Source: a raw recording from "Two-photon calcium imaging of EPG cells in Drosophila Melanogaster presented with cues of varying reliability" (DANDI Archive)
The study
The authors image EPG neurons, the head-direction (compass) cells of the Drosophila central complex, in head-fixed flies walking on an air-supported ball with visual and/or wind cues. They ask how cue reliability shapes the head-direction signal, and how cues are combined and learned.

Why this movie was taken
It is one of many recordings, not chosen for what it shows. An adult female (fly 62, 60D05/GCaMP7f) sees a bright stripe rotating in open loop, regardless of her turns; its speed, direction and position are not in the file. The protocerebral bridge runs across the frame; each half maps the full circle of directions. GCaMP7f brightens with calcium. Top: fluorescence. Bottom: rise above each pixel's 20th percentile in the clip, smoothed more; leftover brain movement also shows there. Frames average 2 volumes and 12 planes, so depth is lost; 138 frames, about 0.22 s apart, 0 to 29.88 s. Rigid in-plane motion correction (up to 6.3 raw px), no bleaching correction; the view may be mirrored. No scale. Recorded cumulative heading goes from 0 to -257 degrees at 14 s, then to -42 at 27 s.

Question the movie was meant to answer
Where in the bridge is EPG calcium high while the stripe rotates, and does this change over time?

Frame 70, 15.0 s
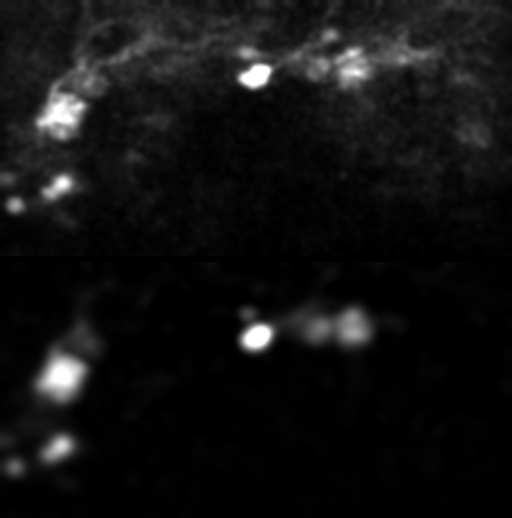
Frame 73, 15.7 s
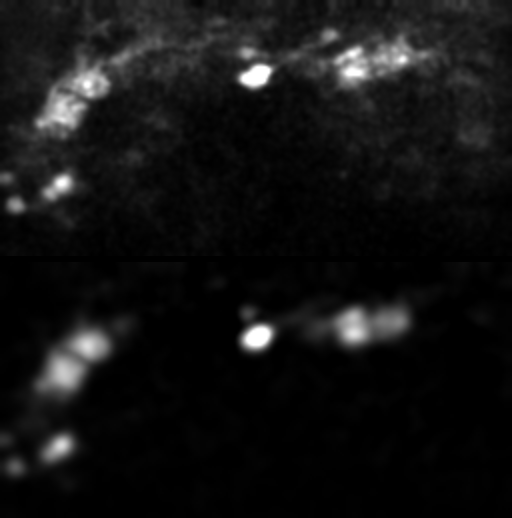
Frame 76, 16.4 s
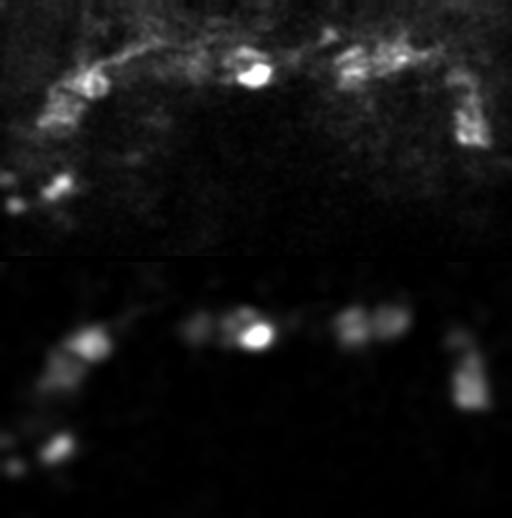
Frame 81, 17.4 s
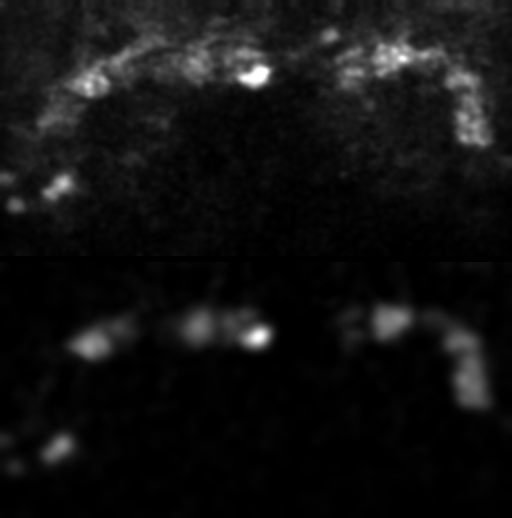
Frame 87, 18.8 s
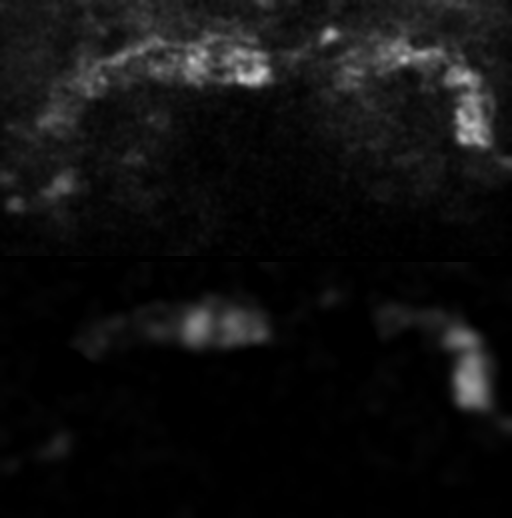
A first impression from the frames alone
The '16 s jump' may be one bump hollowing out and splitting into two peaks that move apart, not a distant site igniting. Seen: at 15.0-15.3 s the core is the second half's lateral end plus the first half's inner EPGs. By 15.7-16.4 s its forward neighbours carry one peak. The first half's lateral end and the second half's medial EPGs, which lie behind the core on the ring, carry another, while the core dims. By 17.4-17.9 s the old core's lateral-end glomerulus is nearly silent and each peak has recruited neighbours further from it. The backward peak wins by 18.8 s and the later slide to 20.9 s continues away from the core. Established: with the standard interleaved EPG map, the old core lies in the shorter arc between the peaks. Notes 13-14 described peaks leaning together across the longer arc; the same data can be read as symmetric divergence. Inference: a normal ring attractor with local excitation should keep its centre active, so central suppression with both flanks favoured would be unusual. It could arise if inhibition or adaptation hits the long-held heading (about 5 s at high activity), or if self-motion and stripe pull opposite ways. Against it, the midline spot stays very bright inside the hollow until about 17.9 s.

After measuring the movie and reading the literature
Two compass bumps briefly coexist before a jump
In one event in one fly, the compass activity moved over by about one step and its old place faded, about a third to half a second later a second patch lit up on the other side of that place, and for about two seconds both coexisted; this looks like a bump splitting but is somewhat better read as a small shift followed by a jump.

What could not be tested comes first. The stripe's path is not in the file and depth was averaged away, so the cause of this event is unknown. It is one event in one fly, in one of six movies examined.

EPG compass neurons usually carry one patch of activity whose place on the ring stands for heading. The first reader suggested that near 16 s this patch hollowed out and split into two peaks that moved apart.

Much of the picture is real. Each half of the bridge independently shows two peaks in frames 75-83 (16.1-17.9 s), with the old core glomeruli dim by frame 76 and nearly silent by 82. The gap across the core widened from about 110-120 to 190-210 degrees, in two different measurements. By then the core was no longer in the shorter arc.

The order of events favours a different story. The forward neighbours rose and the core began to fall at frames 72-73; the backward neighbours started at 74-75, at every threshold tried. Correcting for calcium decay with constants from 0.2 to 0.8 s leaves the backward peak absent at frame 73. It did not visibly travel round the far side, and the forward peak brightened again while the backward one was present, so it was not mere afterglow.

I read this as a one-step shift followed by a jump, at about 55%. Ring-attractor modelling, and fly experiments it cites, let small changes slide, while beyond about 90 degrees a new bump emerges before the old one fades.

Several measurements go against me. The unsaturated rim of the midline spot, which belongs with the core or its backward edge, stayed bright until about frame 77. The backward peak begins beside the old core, and both peaks then drift away from it. The first half's core glomerulus is darker than a two-bump fit predicts at frames 76-79, but similar shortfalls occur at frames 83, 85 and 92. Splitting therefore keeps about 20%.

Artefact: averaging two volumes and calcium decay could blur a fast rotation into two peaks, and this probably happened in the same fly's other trial; here the far-side glomeruli were dark. Depth movement is unlikely, because both halves agree, in-plane drift was under one pixel and background was flat, but plane data would be needed to close it.

None of five other movies shows a sustained split; brief two-peak frames occur in two of five. The source paper's open-loop panels, Extended Data Fig. 7, were not visible, and its single-bump fit drops poorly fitted points. What remains new is one spontaneous example of a known kind of transition.

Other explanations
1) Hollowing and splitting of one bump by local inhibition or adaptation. For: separation grows continuously from about 120 deg around the old core; spot persists; Ra lies 0.22-0.26 below the two-bump fit at frames 76-79, and 0.36-0.44 below the best pair of single-bump frames at 75-79. Against: flanks are not simultaneous; the deficit is not specific, since Ra is also about 0.2 low at frames 83, 85 and 92 and La only 0.04-0.13 low at 76-79; the core hardly faded in the hold (La 242 at frame 65, 231 at 70); no sustained repeat in 5 movies. About 0.22.
2) Fast forward rotation round the far side, blurred. For: seen in the sister trial. Against: Ld and Rd near silent here; the 184-192 deg/s rhythm of three other open-loop movies is absent. About 0.08.
3) Depth movement or projection. For: 12-plane mean, corrections up to 6.3 raw px, no plane-resolved data. Against: both halves agree, residual in-plane shift 0.85 px or less, flat background, somata fall with the core, though slowly (250 to 94, frames 69-87). About 0.05.
4) Two bumps attracting across the far arc: the same separation data from the other side of the ring; compatible with the preferred account, not separately weighted.
5) Pure calcium afterglow: rejected by re-rises at frames 79-81 and 92-93.
About 0.10 is left for other causes.

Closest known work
PMC9286743 (passages opened) is the nearest: ring-attractor model in which shifts below about 90 deg slide and larger ones jump, the new bump emerging before the old disappears; it attributes similar effects to Seelig & Jayaraman 2015 and Kim et al. 2017 (neither opened). Same: coexistence, then one winner, above 90 deg. Left as new: one spontaneous example under an open-loop stripe, preceded by a one-step shift the other way, with about 2 s of coexistence.
PMC12321575 (passages opened): the source paper; no split found.
PMC11365315 (passages opened): model of integration versus winner-take-all under cue conflict; no bump split in the passages returned.
PMC12724720 (passages opened): visual inputs to head-direction cells are GABAergic, which makes local visual suppression possible; no split in the passages returned.
PMC9584540 and PMC5440168: abstracts only.

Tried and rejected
Could not be run: alignment to the stripe (path not in file), plane-resolved data, raw frame rate, EB imaging, glomerulus anatomy (sites were assigned by functional correlation).
Stripe-speed recovery: periodograms find 184-192 deg/s in three open-loop movies (positive controls) but here only the scan's low edge (40 deg/s, family p 0.014-0.031 in flank traces), so no stripe phase.
PCA phase embedding was not evenly spaced, so not used.
Pair-of-frames fit: library lacked narrow shifted bumps; the free two-bump fit improves R2 from 0.72-0.80 to 0.88-0.90 at frames 75-79 but does not discriminate hollow from jump, because one shared bump shape leaves core deficits in single-bump frames too.
My earlier statement that the spot was uninformative: withdrawn, its unsaturated rim can be read.
Heading: slow turning at 15-17 s (-218, -209, -205 deg), though it follows a 58 deg turn and a 39 deg reversal at 13-15 s; 1 s sampling cannot test a link.

